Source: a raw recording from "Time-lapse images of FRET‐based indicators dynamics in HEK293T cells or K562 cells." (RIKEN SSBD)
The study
Clustered protocadherins are cell-surface adhesion proteins involved in neuronal self-recognition. Mouse protocadherins lacking the intracellular domain and carrying a FRET donor or acceptor in the ectodomain are expressed in separate cell populations, which are mixed and imaged 24 h later. The collection compares original with optimized linkers, and matched with mismatched protocadherin pairs.

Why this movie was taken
It is one of several recordings of a mismatched pair with optimized linkers. Live human HEK293T cells express either γB2 with mTurquoise2 (donor) in EC1 or a γB2γA3 chimera (γB2 with EC2-EC3 from γA3) with Venus (acceptor) in EC5. Top panel, cyan: donor, 405 nm excitation. Bottom, yellow: acceptor excited directly at 515 nm, not a FRET channel. Both show the same 27.6 x 7.2 µm field at a cell-cell contact, in one confocal plane; 60 frames, about 1.03 s apart, 0 to 60.7 s. Between frames 10 (9.2 s) and 11 (10.3 s), a 515 nm pulse was aimed at an undrawn 2.8 µm circle, about 22% from the left and 50% from the top of each panel. Lightly smoothed, enlarged 3x; fixed contrast per channel, no drift or fading correction.

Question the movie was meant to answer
Do donor and acceptor signals change in or outside the targeted circle after the pulse, and is there evidence of FRET between these two proteins at the contact?

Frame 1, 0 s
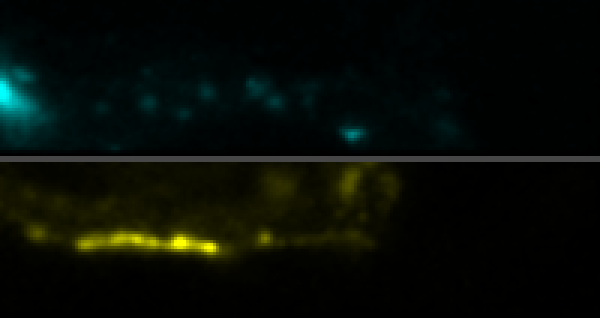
Two populations of HEK293T cells meet here, each displaying a different protocadherin. In other work, clustered protocadherins bind across a contact as antiparallel dimers, with EC1 facing EC4 and EC2 facing EC3. Binding is strong only when these domains match, which lets neurites recognise self. Such pairing should bring donor in EC1 near acceptor in EC5 of the partner. The chimera keeps EC1 and EC4 of γB2 but carries EC2-EC3 of γA3, so γB2 should engage it poorly. The pulse will test this: destroying Venus should brighten mTurquoise2 locally, but only where the two were close enough for energy transfer.

Before the pulse, the Venus chimera is concentrated along a thin, uneven membrane line with a bright stretch of about 6-7 µm, and is weaker and diffuse elsewhere, probably intracellular or out-of-focus membrane. The target falls on this bright stretch. γB2-mTurquoise2 instead occupies scattered puncta, probably vesicles or small membrane clusters, plus an intense patch at the left edge of the field; it forms no matching line. The two proteins are thus not visibly co-enriched, as expected for a mismatch. Acceptor enrichment alone does not show trans binding, and resting donor brightness cannot reveal FRET.

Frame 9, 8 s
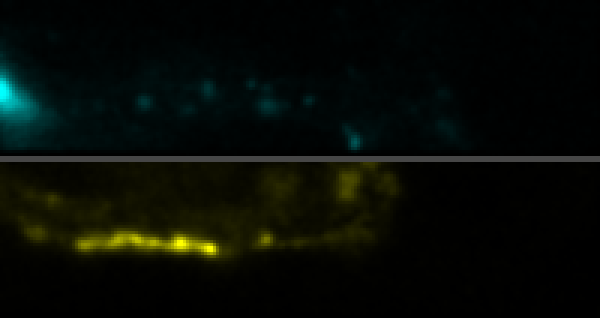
The donor cell is moving γB2-mTurquoise2 around while the chimera stays in place at the contact. A small donor punctum leaves the edge of the intense patch and travels roughly 2 µm along the contact in the first 4 s, then is lost, probably out of focus. That speed, near 0.5 µm/s, suits motor-driven transport, so at least some puncta are probably vesicles rather than surface clusters. Farther along, two puncta draw together by 3-4 s and separate into several by 7 s; whether any fused is unresolved. A brighter donor body compacts and extends a short tail, as a tubulating endosome might.

The Venus line keeps its shape and bright nodes, dimming at most slightly, consistent with a stable membrane-bound pool, though stability alone does not prove trans binding. Donor puncta mostly lie just across this line from the diffuse Venus, probably inside the partner cell. Their movement will complicate the FRET test: a vesicle entering or leaving the target changes donor brightness without unquenching.

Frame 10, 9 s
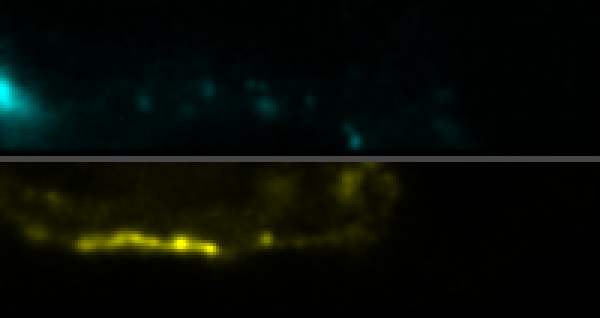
The system holds steady through the last second before the pulse, so this is its resting baseline. The Venus chimera keeps its line and its two brightest nodes in place along the contact, with no change beyond frame-to-frame flicker, as expected if most of it sits in a slowly exchanging membrane pool. The donor cell's γB2-mTurquoise2 puncta barely shift. A faint extra spot beside one group could be a small vesicle drifting into focus, or noise, and the tailed donor body is essentially unchanged.

The baseline limits what the pulse can show. Along the targeted membrane, mTurquoise2 is a diffuse haze, above the cell-free background but several times dimmer than the nearby puncta and no brighter than haze elsewhere in the donor cell. One donor punctum lies near the target's edge, just off the Venus line, and the intense donor patch lies outside. With so little donor beside the Venus, few pairs are likely to be available for energy transfer, so any unquenching would be faint and best judged from the averaged haze along the line. Failure to brighten would fit weak mismatched binding but could also reflect scarce donor.

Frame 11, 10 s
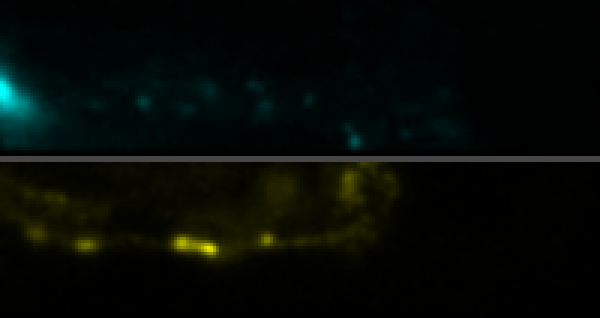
The pulse destroys about 90% of the targeted Venus fluorescence. The chimera's line at the contact loses its middle, leaving a gap of roughly 3.5 µm with bright membrane on both sides. The protein has almost certainly not left the membrane; its fluorophores have been bleached. Diffuse Venus just inside the acceptor cell falls by about 60%, and the flanking membrane dims by 20-30%, probably from light spreading beyond the 2.8 µm circle. Unbleached chimera has not yet filled the gap, consistent with slow lateral exchange.

The donor channel responds faintly but at once. Averaged along the bleached membrane, the mTurquoise2 haze rises by about 40% in this one frame, a small absolute gain but far above flicker, and the rise follows the Venus line. The punctum at the target's edge changes only within its own flicker. Unquenching would look like this; so would bleached Venus turning cyan, or cyan protein photoactivated by the pulse, both reported artefacts (PMC3072413). In matched γB2 contacts of this study the donor gain is about five times larger per Venus lost, if display scales are comparable, while mismatched contacts with far more donor gain as little as this one. A gain that ignores donor amount is probably mostly not FRET, though weak transfer cannot be excluded.

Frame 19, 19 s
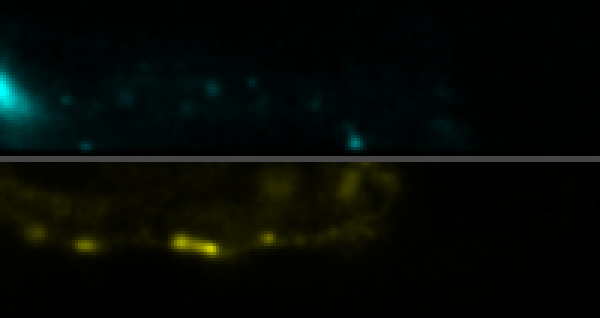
The bleached contact stays almost empty of fluorescent chimera for the next 9 s, so little Venus protein moves in from either side. The haze just inside the acceptor cell behaves differently, regaining about a fifth of its loss within 3-4 s, as a mobile internal or out-of-focus pool would. The line regains only a few per cent at most, and the nodes beside it hold their positions, fading gradually. Venus also dims well outside the target, so imaging itself is probably bleaching it and may hide a small recovery. Slow exchange fits confined membrane clusters, but does not identify what holds them.

The donor haze along the bleached membrane stays about a quarter to a third above its level just before the pulse. That persistence fits unquenching while Venus stays dark, but a stable photoproduct would persist too. The punctum in the target drifts about 0.9 µm toward the intense donor patch and fades, so vesicle traffic does not explain the rise along the line. The largest donor change lies about 6 µm from the target: a punctum flares at 13 s, blurs at 14 s and is gone by 15 s, probably a vesicle crossing the focal plane. The tailed body stretches into a tubule, then gathers again at one end by 17-19 s.

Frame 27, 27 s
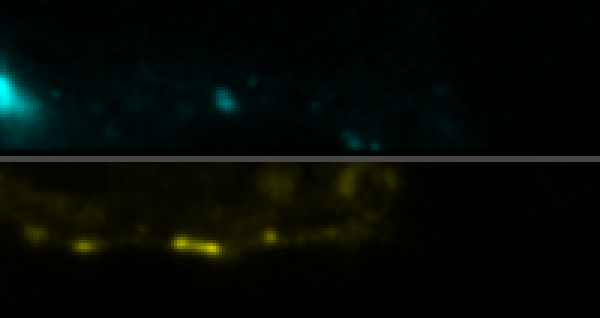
The donor cell keeps rearranging its γB2-mTurquoise2 carriers, while the bleached contact remains largely unrecovered. About 4 µm from the target centre, diffuse donor signal gathers beside a small punctum at 22-24 s, brightens into an elongated body by 26 s and compacts by 27 s. Probably a larger endosome is moving into focus and may be meeting the punctum; fusion is unresolved. Unquenching is unlikely there, because the rise begins over 10 s after the pulse, outside the circle, with no matching local loss of Venus. The tailed body dims, and a separate small punctum appears about 1.5 µm away at 24 s, then draws closer; its origin is unclear.

Inside the target, a faint donor punctum is lost by 26-27 s, which lowers the circle's total donor, yet the haze along the bleached line itself still sits some 15% or more above its pre-pulse level while neighbouring haze has faded. A weak Venus spot becomes slightly clearer just inside the acceptor cell from the gap, possibly a vesicle or slight recovery, but the line does not refill. The residual donor rise still cannot separate weak FRET from a pulse artefact.

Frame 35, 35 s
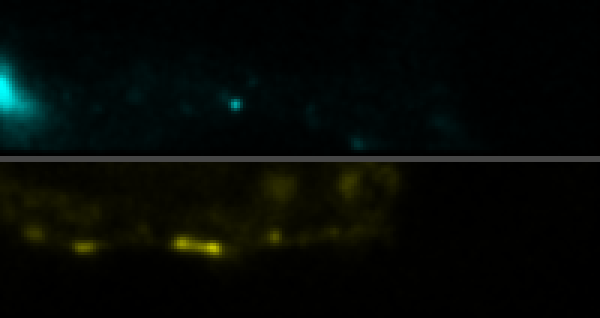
The donor cell splits or separates a γB2-mTurquoise2 carrier outside the target. The body that had gathered about 4 µm from the target centre resolves into two puncta roughly 0.8 µm apart by 30 s, so either an endosome divided or two touching vesicles parted without lasting fusion. One then sharpens into a compact, bright spot at 34-35 s while its neighbour fades, probably as they move through the focal plane. Venus does not drop there, so unquenching is a poor explanation.

The tailed body's neighbouring punctum closes in at 28 s and is no longer distinct at 30 s. It may have docked, fused or left focus. The body then sends out a brief, faint extension at 31 s, dims, and is a small spot by 35 s.

The bleached membrane still does not refill, and the weak Venus spot beside the gap fades, weakening the earlier hint of recovery. The donor haze along the bleached line remains slightly above its pre-pulse level, with no new step, so the small rise made by the pulse is being held rather than built up.

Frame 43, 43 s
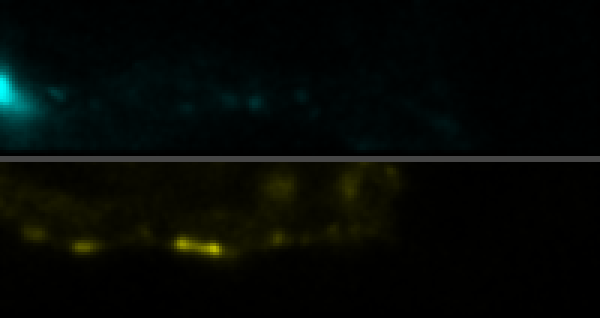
The donor cell sends out another γB2-mTurquoise2 carrier while the bleached contact stays largely empty of fluorescent Venus. At 39 s an elongated carrier appears beside the intense donor patch, advances about 0.8 µm toward the target by 40 s, then nearly stalls, still outside the circle. It may have left the patch or entered focus there.

The compact punctum seen at 35 s holds until 36 s, then moves about 1 µm away from the target by 40 s, stops and dims. Its neighbour reappears at 38 s, parts from it to nearly 2 µm and partly closes again, so the two carriers had not fused. Short runs with pauses suit transport along cytoskeletal tracks, and the dimming probably reflects loss of focus.

The weak Venus spot beside the gap is intermittently visible again, so its earlier fading was probably flicker; it does not grow into a refilled line. The faint donor excess along the bleached line persists, without any further rise that would strengthen the case for FRET.

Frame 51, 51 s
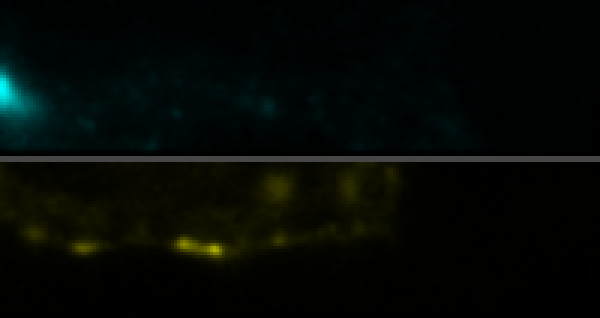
The donor cell moves a γB2-mTurquoise2 carrier inward from the contact, while the bleached membrane still does not recover. The elongated carrier beside the intense patch is briefly V-shaped at 44 s, as a bending tubule or two overlapping carriers might be. It then covers about 1.5 µm by 47 s and only about 0.5 µm more by 51 s. This run and slowdown suit motor transport followed by loose tethering or a change of track. It stays outside the target and goes deeper into the donor cell, so it is probably an internal vesicle rather than surface protein.

Farther along, the compact punctum and its neighbour blur into a faint bar at 48 s. A single dim spot, shifted about 0.6 µm away from the target, remains by 51 s; fusion and loss of focus cannot be separated.

Venus keeps its gap and flanking nodes, and the weak spot beside the gap only flickers. Donor haze along the bleached line fades slowly with the rest of the cell but stays above the level just before the pulse, leaving the FRET reading unchanged.

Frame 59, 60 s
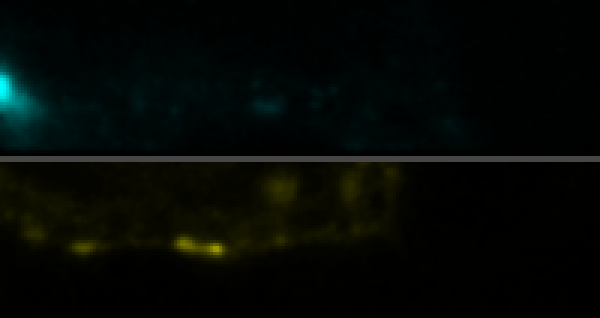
The donor cell keeps reshaping γB2-mTurquoise2 carriers away from the target, while the contact ends about 50 s after the pulse with its Venus gap still open. The elongated carrier beside the intense patch fades into haze by 55 s, probably leaving focus. The dim spot about 6 µm from the target broadens, compacts at 56 s, then spreads into a short bar by 60 s, as a turning tubular endosome or several clustered vesicles might. Some 2 µm farther on, a small punctum gives way to a loose group of about three; splitting and arrival are indistinguishable.

The Venus nodes flanking the gap nearly hold their positions, so the chimera exchanges little along the membrane, although imaging bleaching could mask slight recovery. Donor haze on the bleached line has faded nearly to its pre-pulse level, but neighbouring haze has faded further, so the excess relative to its surroundings has not been lost. The movie thus shows efficient acceptor bleaching with a small, lasting local donor rise. Its size is like that in other mismatched contacts whatever their donor level, so a pulse artefact probably explains much of it; weak FRET is neither shown nor excluded. Scarce donor leaves this a weak test of binding.

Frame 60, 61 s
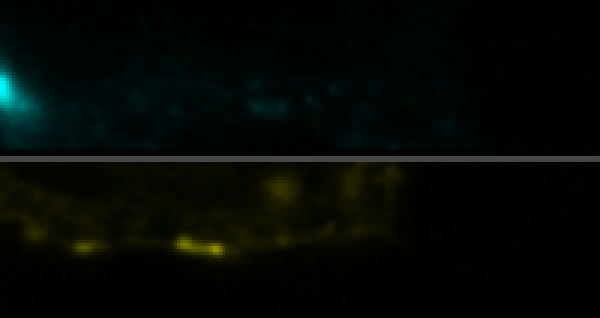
The system barely changes in this last second. The chimera's bleached gap stays about 3.5 µm wide and the flanking Venus nodes stay in place, so slow exchange along the contact still fits, as far as a single step can show.

The donor cell's bar-shaped γB2-mTurquoise2 carrier, about 6 µm from the target, lengthens slightly and looks brighter at both ends. It could be a stretching tubule or two vesicles lying side by side, and one frame cannot tell which. The small puncta beyond it change their pattern, probably through movement or focus. The donor patch and the faint haze near the target vary only within flicker.

The recording therefore ends with the small donor excess along the bleached line still not conclusive for FRET. Poor matching of γB2 with γA3 EC2-EC3 would explain why it is small, but so would too little donor at the membrane. A Venus-only contact given the same pulse would show how much of the rise needs no donor at all.

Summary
Clustered protocadherins are known from other work to bind across contacts through matched EC1–EC4 domains (PMC5106212); γB2 should bind poorly to a chimera carrying γA3 EC2-EC3. Here the Venus chimera formed a bright stretch of membrane at the contact, while γB2-mTurquoise2 stayed in scattered puncta, a diffuse haze and a patch about 6 µm from the target, without a matching line (0-9 s). The pulse bleached about 3.5 µm of the Venus line by 10 s. The gap stayed open to 61 s between persistent Venus nodes, so little unbleached chimera moved in, although gradual imaging bleaching could mask slight recovery. Donor haze along the bleached line rose slightly at the pulse and stayed raised relative to its surroundings.

The donor cell kept moving its protein. One punctum ran at about 0.5 µm/s (0-4 s), a tailed body stretched and regathered (14-19 s), a larger body separated into two (27-30 s), and a carrier moved inward (44-51 s). These are probably vesicles or endosomes on cytoskeletal tracks, entering and leaving the confocal plane.

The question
The movie answers this partly. The acceptor result is clear: between 9 and 10 s about 90% of Venus on the targeted line is lost, with 20-30% dimming of the flanking membrane and slower fading elsewhere afterwards. The donor result is small but real: averaged along the bleached line, donor rises about 40% in the pulse frame and about 30% over the next seconds, far above other frame-to-frame changes. It then fades toward the pre-pulse level, but no faster than its neighbours. Donor flares outside, at 13, 26 and 34 s, lack matching local Venus loss and fit trafficking.

This is not convincing evidence of FRET. The percentage is large only because donor was so dim. In two matched γB2 recordings the bright donor line rises 26-29%, about five times more per Venus lost. In three other recordings of this mismatched pair, donor rises only 2-7% at the pulse and, per Venus lost, about as little as here despite four to thirteen times more donor, if display scales are comparable. A gain independent of donor amount points to a pulse artefact, such as Venus photoconversion (PMC3072413), for much of it. Weak FRET cannot be excluded; Venus-only cells given the same pulse are the missing control.

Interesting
1. The chimera concentrates at the contact without visible donor enrichment. It barely refills the gap, whereas the diffuse Venus just inside regains about a fifth of its loss within 3-4 s. Ectodomain cis-clustering, binding to an unseen acceptor cell, or contact geometry could hold the membrane pool. Slow exchange is fairly certain; its cause is not. Test with a membrane marker and longer FRAP at isolated and contacting membranes, using cis-interface mutants.

2. γB2 carriers run, pause and tubulate, so a protein without its intracellular domain still appears in traffic, although a cytoplasmic motif drives endolysosomal sorting of full-length γA3 (PMC4660814). Unmatched protein may be internalised more, or this may be secretory cargo. Movement is clear; compartment identity is a guess. Test with Rab5, Rab11 and Golgi markers, surface-only labelling and nocodazole, comparing matched partners.

3. A small Venus node beyond the bright stretch drifts about 0.7 µm away from the target by 51 s and is indistinct by 61 s, while the node on the other side of the gap stays put. It could be a mobile cluster, an endocytic site or local membrane movement. I am moderately sure of the drift. Test with a membrane dye, clathrin marker and z-stacks.

